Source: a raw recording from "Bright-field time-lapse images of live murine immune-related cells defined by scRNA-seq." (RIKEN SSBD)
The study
The depositors filmed single live mouse cells in bright field, then isolated each with an automated cell picker and assigned its type by single-cell RNA sequencing. One set covers three cell lines (T cell, leukemia, hematopoietic progenitor), apparently imaged as a mixture (inferred from the file name); the other covers primary blood CD4+ T, CD8+ T and B cells.

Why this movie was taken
It is one of many recordings pairing a cell's appearance with its sequenced type, and was not chosen for any event. This cell was assigned to the hematopoietic progenitor line. Single greyscale panel, transmitted light, one focal plane, Nikon Ti2-E inverted microscope, 20x objective. No fluorescent marker: brightness is optical contrast and depends on focus. 30 frames, 1 min apart, 0 to 29 min. The field is a 32 x 32 µm crop, enlarged 4x to 0.08 µm per pixel with fixed contrast; no frames were dropped or averaged. The crop appears re-centred on the cell in each frame (inferred), so travel cannot be measured. No treatment or stimulus is recorded; medium, temperature and substrate are unknown.

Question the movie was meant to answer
What do the outline, size and internal texture of this live cell look like, and do they change over 29 min?

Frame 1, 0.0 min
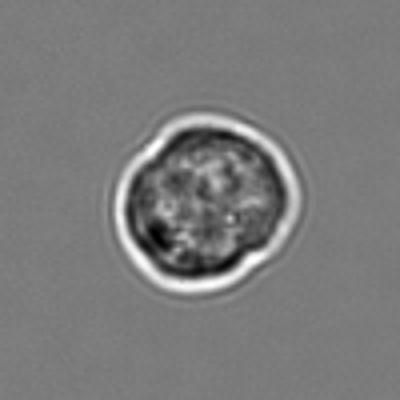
This is a single mouse hematopoietic progenitor-line cell, an immature blood cell type that normally divides repeatedly and retains the capacity to mature. Such cells typically have a large nucleus with a thin layer of cytoplasm containing mitochondria and vesicles. Beneath the membrane, an actin-myosin cortex holds the cell round against internal pressure, and local differences in its tension or membrane attachment let the surface bulge or indent. With no stimulus recorded, the movie probes how much this cell remodels its surface and contents unprompted over 29 min, before sequencing assigns its type.

The cell now looks intact: its continuous, sharply refracting edge suggests a closed membrane around a body about 13 µm across. It is rounded, with no spread lamella or trailing uropod, so it is probably only loosely attached. Two shallow indentations on nearly opposite sides give it broad, low lobes. These could reflect uneven cortical tension or, less certainly, an early cleavage furrow; one frame cannot decide. The interior is granular, consistent with organelles and perhaps chromatin, but no nuclear boundary is clear. One dense, dark body lies near the margin beside a granule-rich area; it may be a vesicle, a lipid droplet or an inclusion, since focus alone can make such structures dark.

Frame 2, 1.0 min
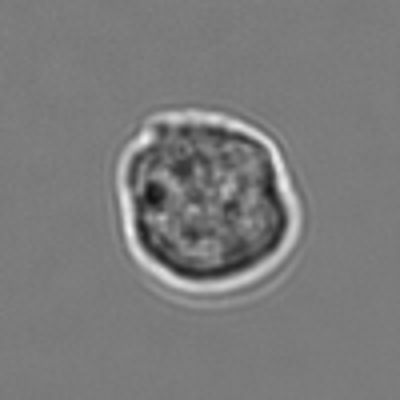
The progenitor cell is actively reshaping its surface: within a minute the opposed pair of indentations has gone. The lower-right one has smoothed into a convex margin, a shallow concavity now lies higher on that flank, and the upper-left notch has sharpened beside a flattened, irregular, thinner-edged bulge. Overall size is about the same, so the cell is probably redistributing cytoplasm as cortical tension rises in some places and relaxes in others. The bulge could be a small bleb or ruffle. This weakens the earlier cleavage-furrow idea, since a furrow should stay in place and deepen.

The dense body has moved about 3 µm along the margin toward the notch and looks rounder, with bright granules still beside it. Cytoplasmic flow, motor transport or partial rolling of the cell could carry it. Rigid in-plane rotation alone does not fit, because the notch barely shifted, but tilting remains possible. The finer granules are rearranged too much to track individually at this interval.

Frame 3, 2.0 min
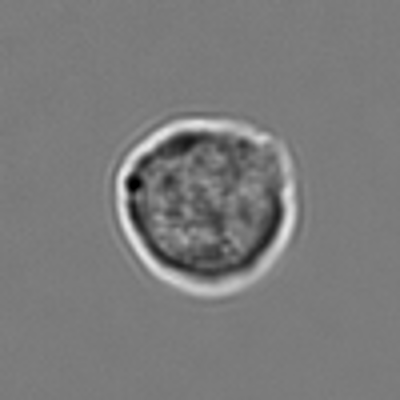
The progenitor cell keeps shifting its surface activity around the margin. The upper-left notch and its bulge have smoothed away, and a new low bulge about 5 µm wide sits on the upper-right flank, between two bright kinks. Its faint edge lacks the dark inner rim seen elsewhere, which fits a shallow bleb: membrane pushed outward by internal pressure where the cortex is weak or detached. In other cells, blebs typically swell and retract within a minute or two as actomyosin rebuilds beneath them. One-minute sampling cannot tell a fresh bleb from the earlier bulge travelling around the edge.

The rest of the outline is rounder, with no opposed indentations, which further weakens the furrow idea. The dense body has shifted about 2 µm to lie against the margin, looking smaller and sharper. That is too little movement for simple in-plane rotation to explain the bulge's new site, although tilting or a focus change could contribute. The body may be a vesicle or droplet beneath the cortex, or a particle on the surface.

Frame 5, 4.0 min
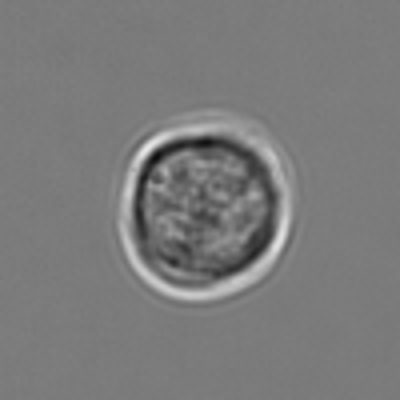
The progenitor cell resolves one surface bulge and apparently starts others, so its cortex is still cycling between local weakening and recovery. The upper-right bulge had largely flattened by 3 min, leaving a nearly round outline. This supports a short-lived bleb pulled back by rebuilt actomyosin, although retraction itself was not resolved. By 4 min the lower-left margin has a thin crescent between the outer edge and a fine inner arc. It is probably a new shallow bleb, with the arc marking the older cortex from which membrane lifted. A faint shelf beyond the upper-right edge may be another protrusion lying out of focus.

The interior keeps a recognisable texture from 2 to 4 min, turning only about 10 to 15° clockwise by 3 min and little afterwards, so the contents moved briefly as one mass. The dense body turned with them but also moved inward, about 2 µm in all, then stayed nearly in place while fading to a small, faint ring. Because the texture persisted and the edge halo broadened, a focus shift or slight tilt explains the fading better than rolling or loss of contents. The body's inward position favours a vesicle or droplet, but a particle on the upper or lower surface remains possible. Overall size is little changed.

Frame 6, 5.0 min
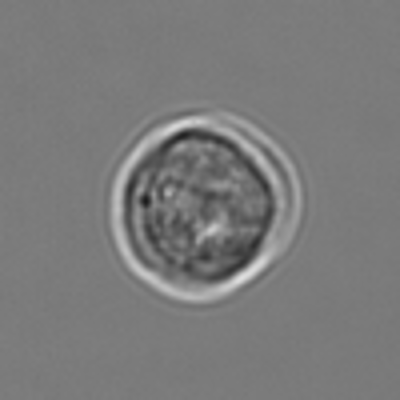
The progenitor cell is enlarging protrusions on two sides, so cortical weakening is now broader than a single local bleb. The faint upper-right shelf has become a distinct crescent nearly 2 µm deep, running along the upper-right and right flank. Its one-sided extent argues against a mere optical fringe, and its weak contrast suggests a thin bleb or ruffle, or one above or below focus. The lower-left crescent has spread up the left flank, perhaps as membrane peels farther from the older cortex. Its inner arc could instead be a nuclear boundary or an overlapping lobe. The cell's outline is over 1 µm wider, more plausibly from redistributed cytoplasm than growth within a minute.

The dense body is probably the sharp dark spot on the left, about 2 µm from its last position. Its return supports focus or tilt, not lost contents, as the cause of fading. It lies just inside the inner arc, not in the clear crescent, so there is no sign here that organelles have entered the protrusion. A new bright interior streak may be a surface fold or organelle cluster.

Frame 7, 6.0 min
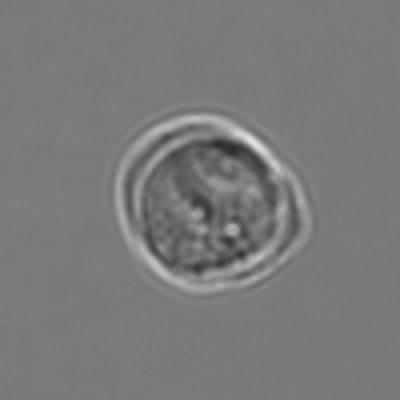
The progenitor cell's two protrusions have moved around its margin. The left crescent now covers the upper-left flank and the top, and the right one has slid to the right and lower-right flank, ending in a blunt corner. The sites they left, lower left and upper right, again show a single sharp edge. Both shifts are clockwise, roughly 60° in a minute, which suggests travelling blebs: membrane peels from the cortex at one end while rebuilt actomyosin pulls it back at the other. Such "circus movements" are known in other rounded cells. The interior texture shows no matching clockwise turn, which argues against simple in-plane rotation of the whole cell; rolling out of the plane, or separate blebs forming and retracting, could look the same at one-minute sampling.

Both crescents, about 1.5 to 2 µm deep, look smooth and granule-poor, as expected if mostly fluid cytosol fills them, although an actin-filled lobe that excludes organelles would look alike. The bright inner arcs enclose the granular body, which fits an older cortex, but a nuclear boundary or an overlapping lobe remains possible. The dense body can no longer be identified and the bright streak is gone; new round bright granules lie near the centre, so contents or focus changed too.

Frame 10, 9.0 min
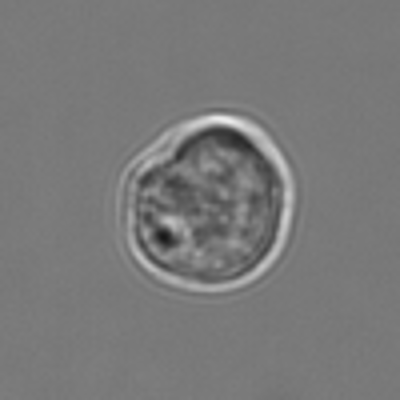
The progenitor cell has pulled in both large protrusions and regained a mostly single edge, as expected if actomyosin rebuilds beneath lifted membrane. Its width fell from about 15.5 to 14 µm with little change in height, consistent with cytoplasm returning to the body. The right crescent was much reduced by 7 min, when a notch and small bulge lay at the lower right, while the upper-left one thinned more slowly, leaving only a faint fringe on the left by 9 min. Because that crescent stayed on the upper-left side instead of continuing clockwise, the travelling-bleb idea is weakened; local retraction fits better there.

A sharp notch then formed at the upper left by 9 min, probably from uneven cortical contraction or a neighbouring bulge. Nothing opposes it, so it does not suggest a cleavage furrow.

A dense body, probably the earlier one, reappeared at the bottom margin by 8 min and lay about 3 µm away at the lower left, farther inside, by 9 min, again among bright granules. This favours a persistent inclusion moved by flow or cell tilting.

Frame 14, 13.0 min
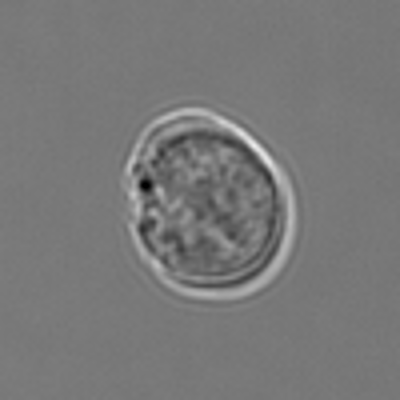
The progenitor cell starts another round of surface protrusion after its quiet phase, so cortical weakening and recovery recur. The upper-left notch vanished by 10 min, arguing again against a furrow. A thin crescent then appeared on the upper-right flank at 11 min, followed by a broadened edge on the right at 12 min and a distinct crescent at the lower right by 13 min. This clockwise order partly revives the travelling-bleb idea, though separate blebs or tilting remain possible. A second smooth crescent, about 1.5 µm deep, formed over the upper left and top between 12 and 13 min, lengthening the cell by over 1 µm, probably by fluid cytosol entering.

The left flank instead stays indented and granule-rich from 12 min, perhaps because organelles crowd there beside an off-centre nucleus. The dense body moved about 2 µm up this flank by 10 min, was unclear at 11 min, and is now compact and sharp against the margin. Its repeated reappearance favours a persistent inclusion; flow, tilting and focus could all contribute.

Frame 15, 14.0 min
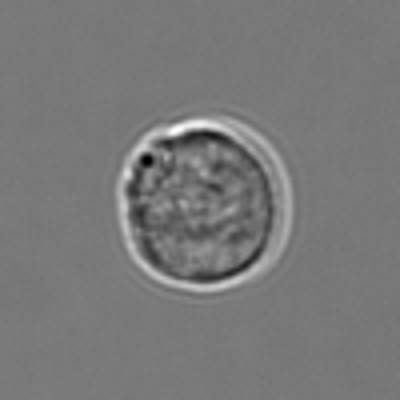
The progenitor cell pulls in most of its two protrusions while lifting, or keeping, membrane on one side, so it rounds up without going quiet. The upper-left and lower crescents are gone, leaving single edges, and length fell from about 15.5 to 14 µm as the indented left flank filled out. Rebuilt actomyosin retracting the membrane and returning cytosol to the body would explain this.

A smooth, granule-poor crescent, about 1.5 µm deep, now runs from the upper right down the right flank. It could be the upper-left bleb travelling clockwise, the lower-right one shifting the other way, or a new bleb, so circus movement stays unproven. A small notch at the upper left probably marks uneven cortical tension; nothing opposes it.

The dense body stayed sharp and moved about 2 µm clockwise along the margin, with granules still beside it. Slight rotation or cortical flow could carry it, but rigid rotation cannot explain the larger crescent changes.

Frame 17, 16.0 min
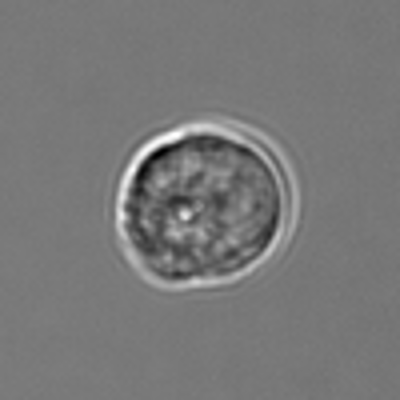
The progenitor cell moves its protrusion around the margin and then raises membrane on two sides, so cortical detachment and recovery continue without a rest. The right-flank crescent shifted clockwise to the lower right and bottom by 15 min, then disappeared there by 16 min. A crescent again occupies the upper right and right flank, while a low, soft-edged bulge swells at the lower left. The bulge could be the first bleb still travelling clockwise, with a new bleb behind it; separate local blebs or tilting fit too. Shallow kinks at the top and bottom are roughly opposed but look like bulge borders, with no deep furrow.

The dense dark body is lost as such. A bright-and-dark granule lay about 2.5 µm inward at 15 min, and a bright spot sits about as far again toward the centre at 16 min. These may be the same inclusion, since defocus can invert its contrast. If so, flow or rolling carried it inward or over the cell's face.

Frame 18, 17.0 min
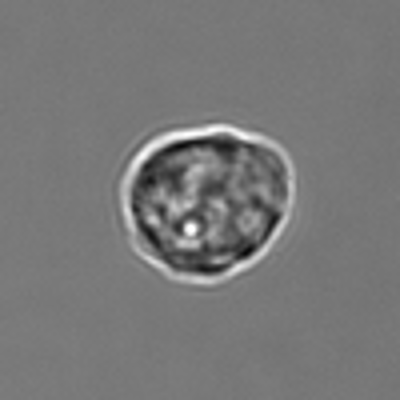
The progenitor cell takes up one protrusion and contracts much of its margin, so bleb recovery continues. The double edge on the right has become a single-edged upper-right lobe with mottled texture reaching the membrane. Granular cytoplasm has probably entered the bleb as the old cortex inside it broke down. Alternatively, the bleb retracted and a broader bulge replaced it. The lobe ends at a kink near the top and another at the lower right, so it has not clearly travelled.

The lower-left bulge has shrunk to a shallow pale pocket outside a dark inner band, while the lower-right flank has flattened. With height down by about 0.7 µm, this fits renewed cortical tension, although tilting or the apparent focus change could contribute. The low bottom bulge has no matching deep furrow.

The bright granule moved about 1 µm toward the bottom, becoming brighter and rounder with a dark ring. This fits a refractile vesicle or droplet, possibly the earlier inclusion at another focus.

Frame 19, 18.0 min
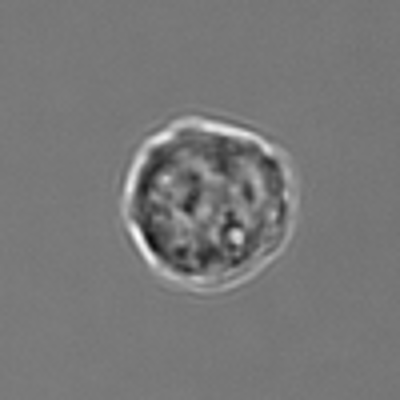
The progenitor cell lifts membrane again, now along a long arc from the upper right to the bottom, so the contraction seen at 17 min was brief. The flattened lower-right flank has become convex, with a faint outer edge about 1 µm outside a broken inner arc, and the cell is about 1.2 µm taller at nearly unchanged width. Cytosol probably entered a shallow bleb there, although an overlapping lobe or a focus shift could also double the edge. The lower-left pocket has closed to one sharp margin, as expected if rebuilt actomyosin pulled its membrane back.

The bright granule, if it is the same one, crossed the lower half toward the new protrusion by nearly 4 µm. The top bulge shifted the same rotational way, counterclockwise, but much less, so rigid in-plane rotation fails; cytoplasmic flow toward the bleb or tilting fits better. This reversal of the earlier clockwise trend weakens steady circus movement.

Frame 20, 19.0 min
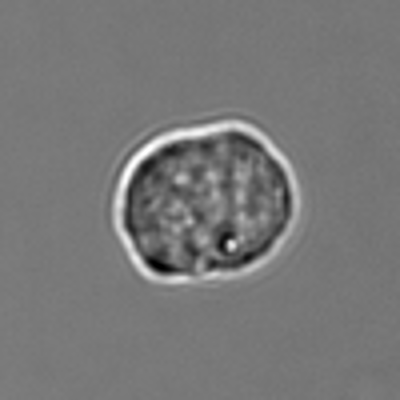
The progenitor cell clears its long bleb and changes shape, becoming about 1 µm wider and 1 µm shorter, as expected if cortical contraction on one side pushes cytoplasm elsewhere. The double edge from the upper right to the bottom is now one continuous margin, with granular contents close behind it. Rebuilt actomyosin probably pulled the membrane back, or the old cortex inside the bleb dissolved. The more even edge halo suggests a focus change too, which could hide a thin remnant.

Shallow dips at the top and bottom are roughly opposed across the longer axis, which reopens a furrow as a possibility. They are faint and accompanied by other kinks, so bulge borders remain likelier unless the dips persist and deepen.

The refractile granule shifted less than 1 µm while the top bulge lies about 3 µm farther clockwise. This argues against rigid in-plane rotation and favours local surface remodelling, and the granule's persistence supports a discrete vesicle or droplet.

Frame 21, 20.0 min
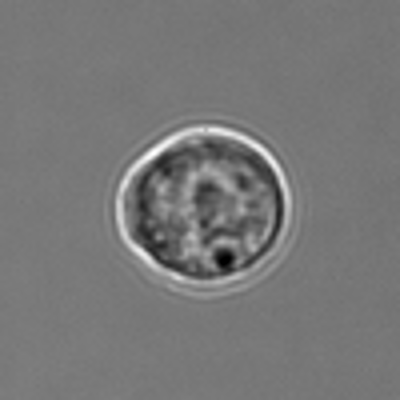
The progenitor cell draws in most of its margin while lifting membrane on the left, so local detachment and recovery continue. It is about 1 µm narrower and slightly shorter at its main edge, with a smoothly rounded top and right side, as expected if cortical tension has evened out there. A smooth, granule-poor crescent about 1.5 µm deep now fills the left flank, between slight flattenings above and below it. It is probably a shallow bleb filled with cytosol, the dark inner arc marking the older cortex, though tilting could expose a similar lobe. A fainter second edge follows the bottom about 1 µm outside the main one, perhaps another thin lobe lying out of focus. The opposed top and bottom dips are gone, so they were not a persistent furrow.

The refractile granule has become a compact dark body in a pale ring, only about 1 µm away. This supports the idea that the earlier dark and bright bodies are one vesicle or droplet whose contrast inverts with its height relative to focus. A dark central patch is newly evident; it could be nuclear material, but the focus change leaves that uncertain.

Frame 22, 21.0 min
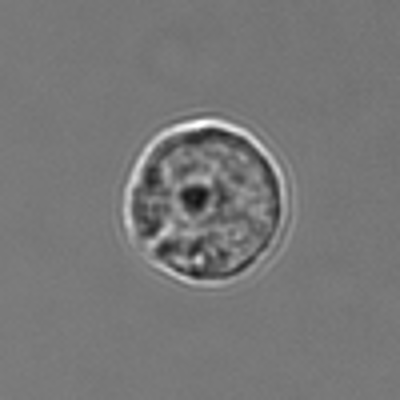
The progenitor cell pulls in its left bleb and becomes nearly circular, about 0.9 µm narrower and 0.6 µm taller at its main edge, as expected if cortical tension returns there and cytoplasm shifts elsewhere. Dark, granular material now reaches the left margin where the smooth crescent lay. Either rebuilt actomyosin drew the membrane back onto the body, or the old cortex inside the bleb broke down and let organelles in. At the lower left, a bright streak runs inward from a dimmer, flattened margin, probably a surface fold left by retraction or a gap between organelle clusters.

A dark body about 2 µm across, ringed by paler material, now sits near the centre. If it is the inclusion, it moved about 5 µm in a minute, which would favour rolling across the cell's face or fast flow. However, it lies only about 1 µm from the earlier central patch, which may have sharpened with focus, and a bright granule near the bottom could instead be the inclusion with inverted contrast. Its identity is therefore no longer secure.

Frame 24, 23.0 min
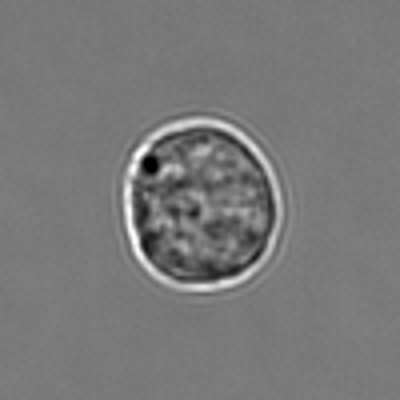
The progenitor cell briefly deforms its surface and then settles into a quiet, smoothly rounded state, as expected if cortical tension becomes more even. At 22 min the dim, flattened lower-left margin had filled out and its inward streak was gone, while a notch formed on the upper-right flank and a kink at the upper left. Both had smoothed by 23 min, leaving one continuous edge with no crescent. The notch was probably a bulge border or a local contraction, and with nothing deep opposite it, not a furrow. The cell ends about 0.4 µm taller and 0.4 µm narrower, so cytoplasm was probably redistributed.

The central dark body moved about 3 µm toward the upper left, then nearly 2 µm more to the margin, becoming compact and sharp. This makes it probably the earlier inclusion rather than nuclear material. With its place at the lower right at 20 min, it has crossed the whole cell in three minutes, roughly retracing in dark contrast the path it took while bright from 14 to 19 min. Passing over opposite faces of the cell, above and then below the focal plane, would explain both the return path and the inverted contrast. Rolling could carry a surface or cortical body that way, but circulating cytoplasm could carry an internal vesicle or droplet too. Sharpening at the edge also fits its entering the focal plane.

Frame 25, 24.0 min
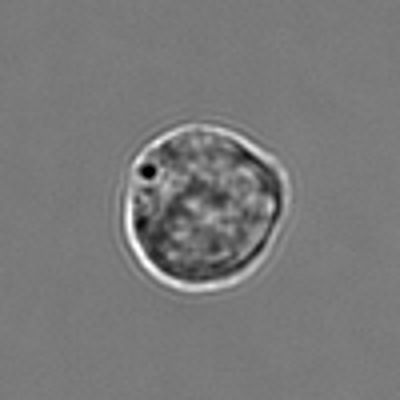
The progenitor cell ends its brief quiet state by pushing out a low bulge on the upper-right flank, so the even cortical tension suggested at 23 min did not last. A blunt, soft-edged shoulder now stands there, with flattened margin above and below it. Cortex is probably yielding at the shoulder while neighbouring regions tighten. The cell is about 0.4 µm wider and 0.4 µm shorter, which fits a small redistribution of cytoplasm. A broad dark band lies just inside the shoulder, but no clear crescent separates membrane from contents, so this could be a very early bleb, a cortical bulge or a slightly tilted lobe.

The upper-left margin has developed a kink and a dimmer edge beside the dense body, perhaps another weak patch of cortex. The body itself stayed sharp and moved only about 0.6 µm, now within a pale ring. That near-stillness while the opposite flank deforms favours local remodelling over whole-cell rolling in this interval.

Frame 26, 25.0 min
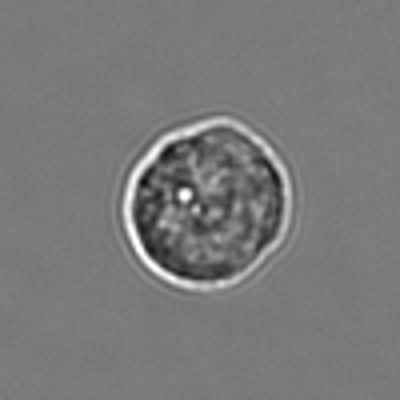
The progenitor cell turns its small upper-right shoulder into a broader lobe reaching from the top to the lower right, so cortical yielding spreads rather than being quickly contained. The lobe has a blunt peak at the top and lies between a shallow concavity on the upper-left side and a kink at the lower right. Its upper part looks pale and granule-poor, as expected if cytosol pushes into weakly supported cortex, but the edge is single, so membrane detachment is not shown. A separate top bulge replacing the shoulder is also possible. The two borders are only roughly opposed and shallow, giving little support for a furrow.

The upper-left margin has regained a strong, continuous edge. The dense dark body there is gone, and a bright granule with a dark ring lies about 3.5 µm inward. It is probably the same vesicle or droplet, its contrast inverted by a change in height relative to focus. Tilting or flow could carry it inward, so the near-stillness noted at 24 min did not last.

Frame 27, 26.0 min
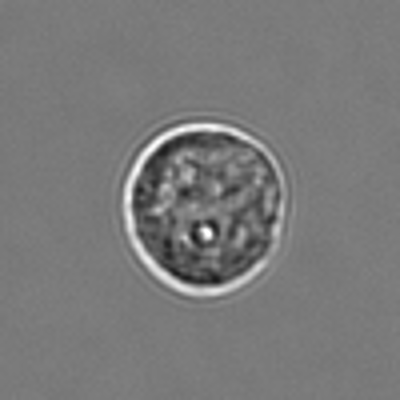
The progenitor cell pulls in its upper lobe and rounds up again, so the spread of cortical yielding seen at 25 min lasted only about a minute. The blunt top peak and the concavity beside it are gone, leaving one smooth, strong edge over the top and left. Width fell by about 0.4 µm at nearly unchanged height, as expected if cortical tension evens out there. The right flank has not settled: its edge is thin and dim, with a slight break and a flattened stretch at the lower right, near the earlier kink. Cortex may be weak there, or that margin may be tilted out of focus.

The refractile granule, if the same one, moved about 3.5 µm toward the bottom, counterclockwise at a nearly constant distance from the cell centre. That could suit in-plane rotation, but the kink shifted little and the neighbouring small granule does not keep its expected position. Cytoplasmic flow or tilting therefore fits better. Its broader dark ring suggests another change in height relative to focus.

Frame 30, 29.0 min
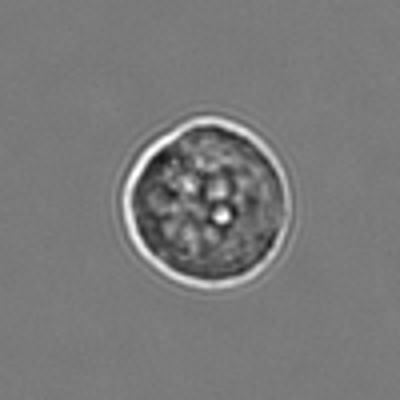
The progenitor cell keeps deforming its cortex to the end, but in low, single-edged lobes rather than the wide, clear crescents seen up to 20 min. By 27 min the weak right flank had recovered a continuous, rounded edge while the left flank pushed into a blunt peak between flattened margins. That peak had smoothed by 28 min, and by 29 min a shallow concavity beside a low top bulge had formed at the upper left. Granular contents lie close behind these edges, so local tension differences probably bend cortex and membrane together, although focus could hide thin blebs. Nothing deep opposes the concavity, so it gives no support for a furrow.

The refractile granule stayed bright and moved about 0.7, 1.2, then 2 µm per minute, first slightly toward the cell centre, then leftward, then back to the right. Several other bright granules appear around it by 29 min, so organelles are still rearranging or coming into focus. The irregular path suits cytoplasmic flow or slight tilting better than steady rotation.

Over 29 min the cell stayed intact, unspread and mostly 13 to 15 µm across, without dividing: its surface and contents remodelled repeatedly without lasting growth.

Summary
A contractile actin-myosin cortex normally holds a rounded progenitor cell against internal pressure. Where cortex weakens or detaches, membrane can bulge out and fill with cytosol within 10 to 30 s, until rebuilt actomyosin pulls it back over 1 to 2 min (PMC4632591). Cortex, myosin and pressure were not imaged, so this is the likeliest reading of the cell's behaviour; actin-filled lobes that exclude organelles, or out-of-focus lobes, could look alike.

The cell lost the opposed pairing of its two indentations within the first minute, then raised low bulges. By 5 to 6 min it carried two smooth, granule-poor crescents about 1.5 to 2 µm deep, probably blebs, which had mostly gone by 9 min. New crescents rose from 11 to 16 min, at 18 min and at 20 min, with repeated losses and shifts between successive minutes. The cell was nearly circular at 21 min and smooth again at 23 min; later deformations were lower and single-edged.

The contents kept a recognisable pattern from 2 to 4 min, turning slightly clockwise, but generally rearranged too much to follow from one minute to the next. A dense or refractile body repeatedly changed position and contrast. The cell neither divided nor spread, and ended intact.

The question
The movie answers this partly. The outline is rounded but changes from minute to minute: indented at 0 min, double-edged at 6 min, kinked at 17 min, nearly circular at 21 min, and slightly indented at 29 min. Measured to the outer halo, the cell averaged about 14.5 µm across at the start, just under 15 µm at its largest and 13.5 µm at the end, with single axes reaching 15.5 to 16 µm while crescents were out. Along the bright edge itself the net change was only from about 13.3 to 12.8 µm, so part of the decrease is a thinner halo, and volume loss is not shown. Texture stayed granular but rearranged, with no secure nuclear boundary. A single focal plane cannot separate internal change from tilting or defocus. One cell cannot define its type: of three other cells assigned to this line, one carried a tapering tail, and a cell from the leukemia line also showed wide clear crescents.

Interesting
1. The cell's clear crescents stop after 20 min, although low lobes continue. Cortical attachment may have strengthened, or the cell may have been settling after handling. Confidence is low: the sharpest parts of the edge were also dimmest from about 5 to 11 min, so focus or image contrast changed too. It is not the whole story, because crescents at 16, 18 and 20 min coexist with a strong edge elsewhere. Longer z-stack recordings with membrane and F-actin markers, with and without myosin inhibition, would test this.

2. The crescents moved clockwise at 5 to 6 and 14 to 15 min, but later changes ran both ways. The interior did not turn with them, so simple in-plane rotation is unlikely. Intermittent circus movement, in which a bleb travels around the cortex, separate blebs or out-of-plane rolling could all fit. Confidence is low. Imaging every few seconds with cortical actin and a fixed internal landmark would separate these.

3. A compact body looks dark at 0 min and bright at 17 and 29 min. Between 14 and 19 min it crossed from upper left to lower right, mostly bright; from 20 to 23 min it returned dark, then was bright again by 25 min. This suggests one vesicle, droplet or surface particle passing over opposite faces of the cell, by rolling or circulating flow. Confidence is moderate for 13 to 29 min but low for its identity with the earlier body. Fast z-stacks with lipid, lysosome, nuclear and membrane dyes would identify it.

